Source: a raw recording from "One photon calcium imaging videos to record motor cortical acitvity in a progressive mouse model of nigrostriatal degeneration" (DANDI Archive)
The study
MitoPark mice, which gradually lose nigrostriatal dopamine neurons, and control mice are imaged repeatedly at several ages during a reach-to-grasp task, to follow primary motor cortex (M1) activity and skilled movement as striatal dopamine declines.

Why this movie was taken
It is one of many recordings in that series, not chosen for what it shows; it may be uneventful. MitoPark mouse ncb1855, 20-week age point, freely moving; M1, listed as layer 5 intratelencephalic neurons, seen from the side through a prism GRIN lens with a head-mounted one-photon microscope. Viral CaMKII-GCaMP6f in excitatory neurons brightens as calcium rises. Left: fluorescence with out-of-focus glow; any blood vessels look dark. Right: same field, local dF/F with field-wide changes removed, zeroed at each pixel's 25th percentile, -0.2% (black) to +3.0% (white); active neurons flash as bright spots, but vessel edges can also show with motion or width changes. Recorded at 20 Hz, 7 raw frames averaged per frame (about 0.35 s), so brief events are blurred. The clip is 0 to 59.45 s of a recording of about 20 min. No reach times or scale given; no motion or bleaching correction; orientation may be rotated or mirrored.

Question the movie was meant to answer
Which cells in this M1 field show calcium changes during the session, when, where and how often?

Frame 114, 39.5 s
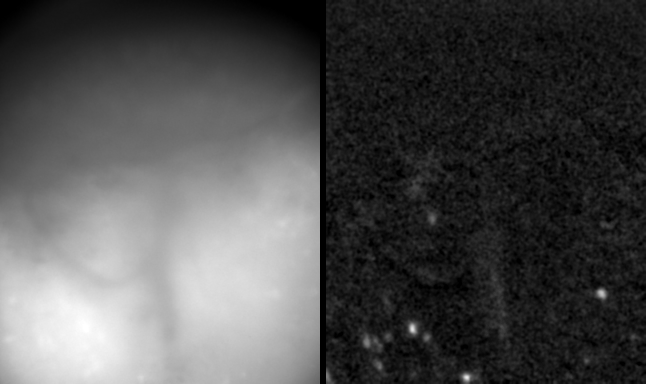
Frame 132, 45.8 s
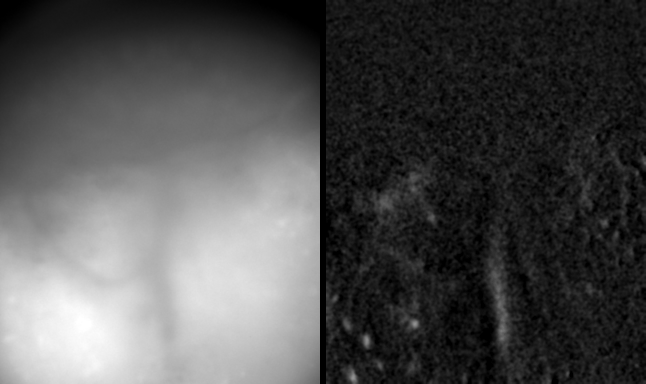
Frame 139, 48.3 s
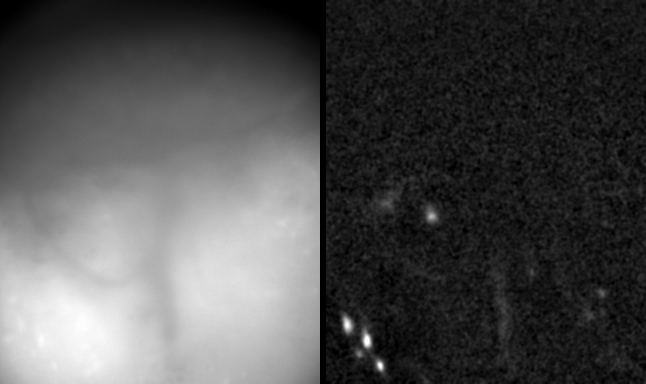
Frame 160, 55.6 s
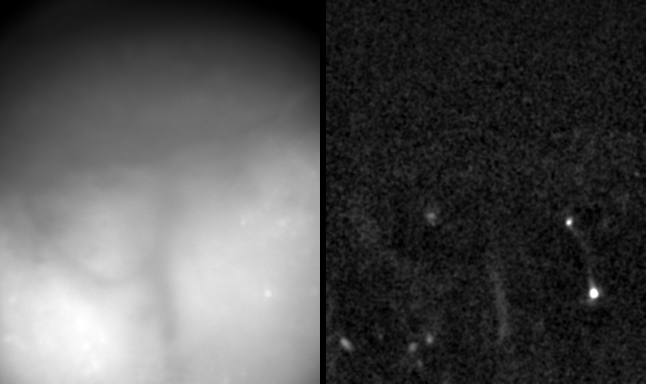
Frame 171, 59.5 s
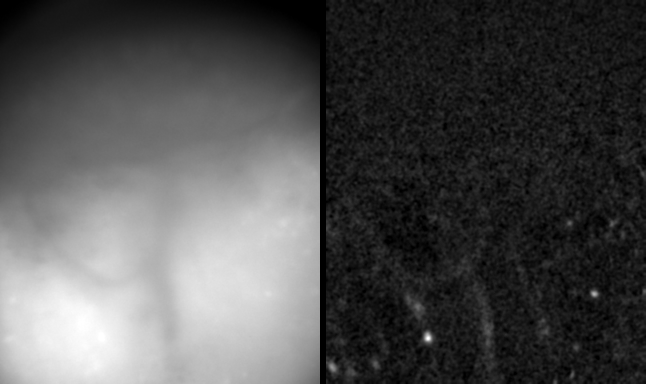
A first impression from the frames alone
Compact hot spot at the end of an active process, brighter than the process itself. Two spots joined by a thin process rise and fall together twice (about 51.8 s and 55.6-56.0 s) and remain as faint points at 59.5 s. The far spot is compact and much brighter than the process between them. An evenly active dendrite would more likely look graded, so the spot may be a dendritic calcium hot spot, a branch point or a stretch in best focus. It could also be a second, co-driven cell. In pyramidal neurons, apical calcium electrogenesis near the main bifurcation is established, but it is rarely resolved with head-mounted one-photon imaging through a prism. If this is one neuron, the recording may allow soma-to-dendrite comparison in MitoPark mice across ages.

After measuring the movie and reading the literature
Two spots flash together, joined by thin process
In one minute of imaging of a mouse's motor cortex, a cell-body-like spot, a thin process and a small bright spot at its far end lit up together twice; whether the far spot is part of the same neuron or a second cell could not be decided.

The tests that would decide this could not be run: independence of the two spots over the full 20 min at 20 Hz, and morphology. What follows rests on one pair and two events.

The structure is real. A pear-shaped bright spot, probably a pyramidal cell body, lights up at about 51.8 and 56 s. A thin process runs from its tapered end to a compact spot 75 px away, which lights up with it in 2 of 2 events. Both lie right of the large vessel. In the unclipped fluorescence panel, after registration, the spots correlate at 0.98 with no lag at 0.35 s resolution; in frames 1-140, without large events, r is only 0.18. The process has z of about 11 and 15 and exceeds all 1,192 displaced copies of its path. Projection cannot have made it, since it appears in single frames. The 7-frame averaging does hide any lag and could merge separate brief events.

The first reader argued that a far spot much brighter than its process suggests a hot spot, branch point or focus. Brightness alone cannot say: one-photon dF/F is divided by out-of-focus glow. The far spot is the narrowest of 24 fitted, and the process looks wider, which suits a focus effect.

Decay gives a partial answer. In event 2 at frames 164-167, soma and far spot hold 0.69 and 0.66 of peak and the process 0.25 [0.00-0.49]. Far-spot width stayed steady. But two frames earlier the intervals overlap, the window contains a 0.6 px lateral shift, and in event 1 the process is separable from the soma but not from the far spot. Faster decay in dendrites than somata is published for layer 5. A far spot that decays like a soma is therefore suggested by 1 of 2 events.

A further result goes against one neuron. In frames 141-145 the far spot averages 0.33%, against at most 0.09% in any 5-frame window of frames 1-136, with the soma silent. The signal is partly elongated and may be another structure. It occurred once.

I put a distinct compartment of one neuron at about 35%, a second co-driven cell at 30%, and a purely optical effect at 30%. The cause is untested.

None of five other movies, including two controls, gave a convincing repeat; five pairs in two crowded fields passed the ridge threshold but did not look alike. Nothing here bears on dopamine loss. The passages read of the source preprint analyse CNMF-E cells and do not mention dendrites. By inference, a far spot like this could be counted as an extra, highly correlated cell.

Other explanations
1. Second, co-driven cell that the process reaches or passes, about 30%. For: soma-like decay in event 2; partnerless signal at 141-145; process brightens toward both ends (0.33, 0.15, 0.24). Against: 0 of the other 316 pairs here reached r 0.8, though with two events coincidence is easier than r suggests; the far spot is unusually small; the process ends on it.
2. Purely optical, the same dendrite coming into focus or running along the viewing axis, about 30%. For: far spot sharper than the process; decay separated from the far spot only in the 164-167 window of event 2, which contains a 0.6 px lateral shift. Against: focus should scale brightness and not change decay; far-spot width stayed steady.
3. Artefact of motion, clipping, averaging or background subtraction producing process or co-activity, under 5%. Unclipped data, registration, gradient regression, flank subtraction and the path null leave it in place.
4. The 141-145 signal belongs to a separate overlapping structure. Plausible because it is partly elongated; it would remove the evidence for independence without settling the others.

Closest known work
Nearest opened: PMC6974354 (passages read), two-photon GCaMP6s imaging of layer 5 soma, trunk and tuft in mouse V1. Same: soma and dendrite highly correlated, with slower rise and decay in the soma than in dendrites. It reports only 1.4% of tuft events without a somatic event. Different: V1, two-photon, known morphology; the passages read report no compact far spot with soma-like decay. What is left as new is one anecdotal example by one-photon prism imaging in freely moving M1, with the identity of the far spot open.
PMC13252005 (passages read): same preparation, cell-level analysis only.
PMC12318034 (not opened; abstract): head-mounted two-photon imaging of dendrites in freely behaving animals.
PMC13537764 (not opened; abstract): tuft and soma imaging of frontal layer 5 neurons by two-photon.
PMC8211867 (opened with a word search in a check, no matching passages): abstract reports apical dendrite imaging in macaque motor cortex by two-photon.

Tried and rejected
Right-panel traces for amplitude ratios: rejected, soma clipped. Correlation of all local maxima: rejected, because vessel-edge and motion pairs gave r up to 0.97; replaced by annulus-subtracted traces. Minimum-cost path test: rejected, failed the positive control; replaced by curved-template ridge minus flanks. Event maps of seven other spots on the same side showed no comparable process of their own. Onset lag: none resolved at 0.35 s per frame. My earlier argument that the process had already faded by frames 163-164, before the lateral shift, is withdrawn: the bootstrap interval overlaps the far spot's. Subtracting the pre-event far-spot level (0.33%) from event 1 would lower the far spot's trough ratio toward the process's, so event 1 does not support different decay (inference).

